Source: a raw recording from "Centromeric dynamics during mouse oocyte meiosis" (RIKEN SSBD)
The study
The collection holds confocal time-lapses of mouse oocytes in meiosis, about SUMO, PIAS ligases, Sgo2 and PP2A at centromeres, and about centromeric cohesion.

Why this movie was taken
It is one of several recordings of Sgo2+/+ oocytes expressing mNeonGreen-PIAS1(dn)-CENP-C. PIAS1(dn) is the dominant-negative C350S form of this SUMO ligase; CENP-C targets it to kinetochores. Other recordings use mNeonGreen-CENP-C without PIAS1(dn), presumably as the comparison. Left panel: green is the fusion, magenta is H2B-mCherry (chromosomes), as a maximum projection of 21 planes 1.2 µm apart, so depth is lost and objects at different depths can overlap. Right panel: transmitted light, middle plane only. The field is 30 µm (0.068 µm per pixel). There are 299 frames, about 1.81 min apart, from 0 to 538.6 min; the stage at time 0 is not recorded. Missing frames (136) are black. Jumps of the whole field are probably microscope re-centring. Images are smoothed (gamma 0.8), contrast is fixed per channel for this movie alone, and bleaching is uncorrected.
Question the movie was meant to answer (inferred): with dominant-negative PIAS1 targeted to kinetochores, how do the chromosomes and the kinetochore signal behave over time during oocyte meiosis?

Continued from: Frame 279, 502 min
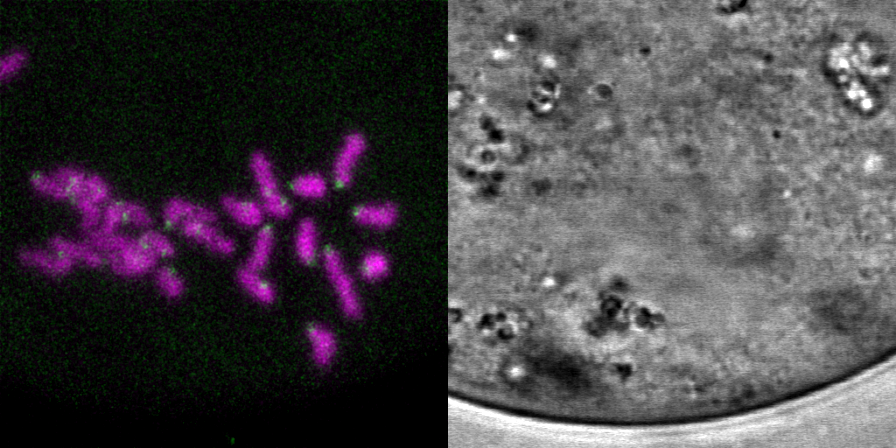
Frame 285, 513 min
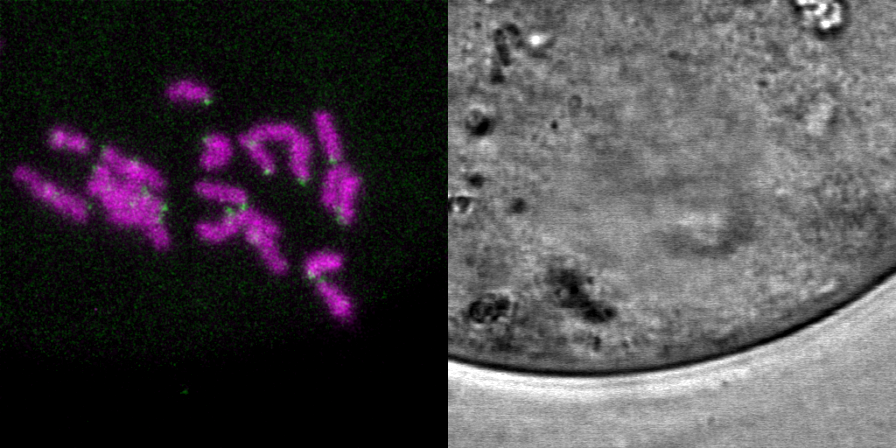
The oocyte remains in meiosis II, with chromosomes spread around the probable spindle pole and a more compact central mass, now about 5 by 7 µm. A clear gap separates the two groups. Poleward escape may have depleted the mass, but two bodies now stand apart on its far side, and chromosome identities cannot be followed between 504 and 513 min.

Sister pairing looks mixed. Near the cortex, where one plump body lay at 504 min, two arms now meet at fusion spots under 1 µm apart, as expected of a dyad opening toward view. The separated rods I took for sisters at 502 min may therefore have been neighbours, or have come back together, so that reading weakens further. By contrast, a horseshoe-shaped body carries kinetochores at its free ends, about 2.5 µm apart: probably two single chromatids with overlapping arms.

The longer far-side rod seems to bear fusion toward the mass, so it does not support the second pole. Synchronous anaphase II is still not shown.

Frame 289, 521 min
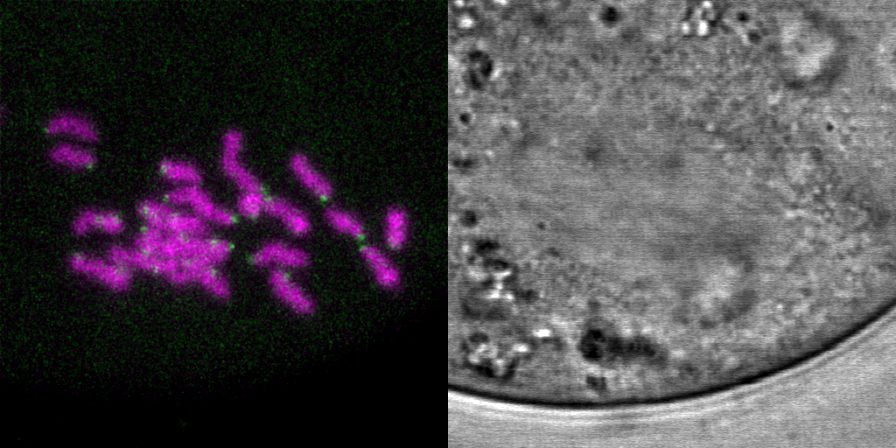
The oocyte is still in meiosis II, with chromosomes strung along both sides of a central mass and no synchronous anaphase II. The mass now covers about 7 by 9 µm, and the gap to the pole group has narrowed. Its compactness at 513 min was therefore probably due to spindle tilt, and is poor evidence for depletion by poleward escape. Two rods at its edge point kinetochores toward the pole group, as expected of pull from that side.

About nine bodies in the pole group no longer form a ring, and the horseshoe is no longer recognisable. Two arms beside an end-on body meet at fusion spots roughly 0.6 µm apart, as expected of a dyad still joined at its centromere. Nearer the cortex, two rods also meet at their kinetochores, which could mark a dyad or two chromatids sharing a pole.

At least four bodies are visible on the far side, near the edge of the field, so more may lie beyond it. Two are parallel slender rods with fusion at opposite ends, better explained as separate chromatids than as a joined dyad. Cohesion loss still looks partial under PIAS1(dn).

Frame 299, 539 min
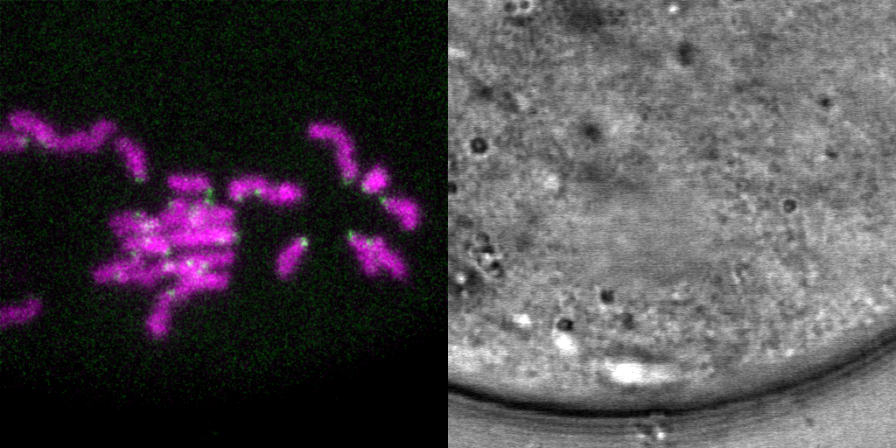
The oocyte ends the recording still in meiosis II, with a central plate-like mass and chromosomes scattered on both sides, and without a synchronous anaphase II. In the mass, bodies lie parallel along the probable spindle axis, with many fusion spots in the interior and arms extending to both sides, as expected if remaining dyads are still under balanced pull.

One rod gives a good candidate for poleward escape. At 535 min its kinetochore juts from the mass toward the pole group; at 539 min a rod lies alone about 3 µm beyond the mass, kinetochore leading. It probably is the same chromatid, although spindle tilt may contribute. Several pole-group bodies again point kinetochores toward a shared open space, one with two arms and possibly a dyad.

By 533 min about seven or eight bodies are visible on the far side. Loss from both sides fits partial cohesion failure under PIAS1(dn). A control oocyte expressing CENP-C alone kept nearly all its chromatin in one compact mass for over an hour in meiosis II, while a second PIAS1(dn) oocyte also held chromosomes away from its central mass for hours, so the outliers probably go with PIAS1(dn), although so few oocytes cannot prove it.

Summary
In meiosis I, arm cohesin joins homologues in bivalents. Cutting it releases them, while protected centromeric cohesin should hold sisters together until anaphase II. This oocyte begins with loosely arrayed bivalents carrying kinetochore-targeted PIAS1(dn), probably in late prometaphase or metaphase I, with several kinetochore pairs facing apart (0 min). Between about 65 and 72 min the homologues separate; by 87–99 min one set is entering a polar body. The retained set goes straight into meiosis II without forming a nucleus, spreading from about 119 min. At 150 min at least one chromosome still looks like a joined dyad. The array scatters over about 24 µm by 174 min, and by 222 min a plate coexists with outlying bodies, several probably single chromatids. For the remaining five hours chromosomes occupy a central mass and groups on both sides. Many outliers gather kinetochores inward and arms outward, probably around unlabelled spindle poles (334, 492 min). Two V-shaped pairs open into separate rods (434–445 and 481–492 min). Spindle tilting repeatedly changes the apparent arrangement. At 539 min the plate-like mass persists, with no synchronous anaphase II.

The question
The movie answers this partly. Fusion spots mark kinetochores throughout, though they grow fainter along with the cytoplasmic signal, perhaps from bleaching. PIAS1(dn) did not prevent loose alignment or anaphase I (54–76 min), and probable dyads at 87 and 150 min argue against complete loss of centromeric cohesion in meiosis I. Meiosis II is abnormal: chromosomes leave or never join the plate, and slender one-kinetochore rods suggest premature, partial sister separation (222, 314, 334, 445, 492, 539 min). A control oocyte expressing CENP-C without PIAS1(dn) also scatters its chromosomes about 105–125 min after anaphase I, but then gathers nearly all of them into one mass. At comparable times (237–271 min) about half the visible chromatin area here lies outside the largest mass, and a second PIAS1(dn) oocyte looks alike. The outliers, not the scattering, therefore probably go with PIAS1(dn). Intact dyads attached to one pole, hidden sisters and overlap remain alternatives, and no sister pair could be followed securely. With one control reaching meiosis II, and that one ending about 3.5 h after anaphase I, the cause is not proved, nor is failure of Sgo2–PP2A protection shown.

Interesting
1. The scattering appears in meiosis II, after largely orderly homologue segregation. Weakened centromeric cohesion might yield only when sisters are pulled apart. Alternatively, separase may be incompletely re-inhibited: in mouse oocytes pericentromeric cohesin is largely unprotected in metaphase II, so separase inhibition keeps sisters together (PMC12436617). I am moderately confident of the timing, but not of the mechanism. Removing microtubules after anaphase I, or inhibiting separase then, would separate pulling from cleavage; Rec8 and Sgo2 staining would test protection.

2. Outliers remain condensed near the probable poles while the central mass persists for hours. Meiosis II arrest may continue despite sister separation, with APC/C still restrained. The persistence is clear, the chromatid identity only probable. Cyclin B and securin reporters, with chromosome spreads, would test this.

3. The group toward the polar body or cortex is conspicuous from 222 min, while far-side bodies often look fewer. Pole strength or chromosome position after meiosis I might bias escape. My confidence is low, because tilt, imaging depth and field edges hide bodies. Labelled tubulin and poles, a larger volume and three-dimensional kinetochore tracking could show whether the bias is real.

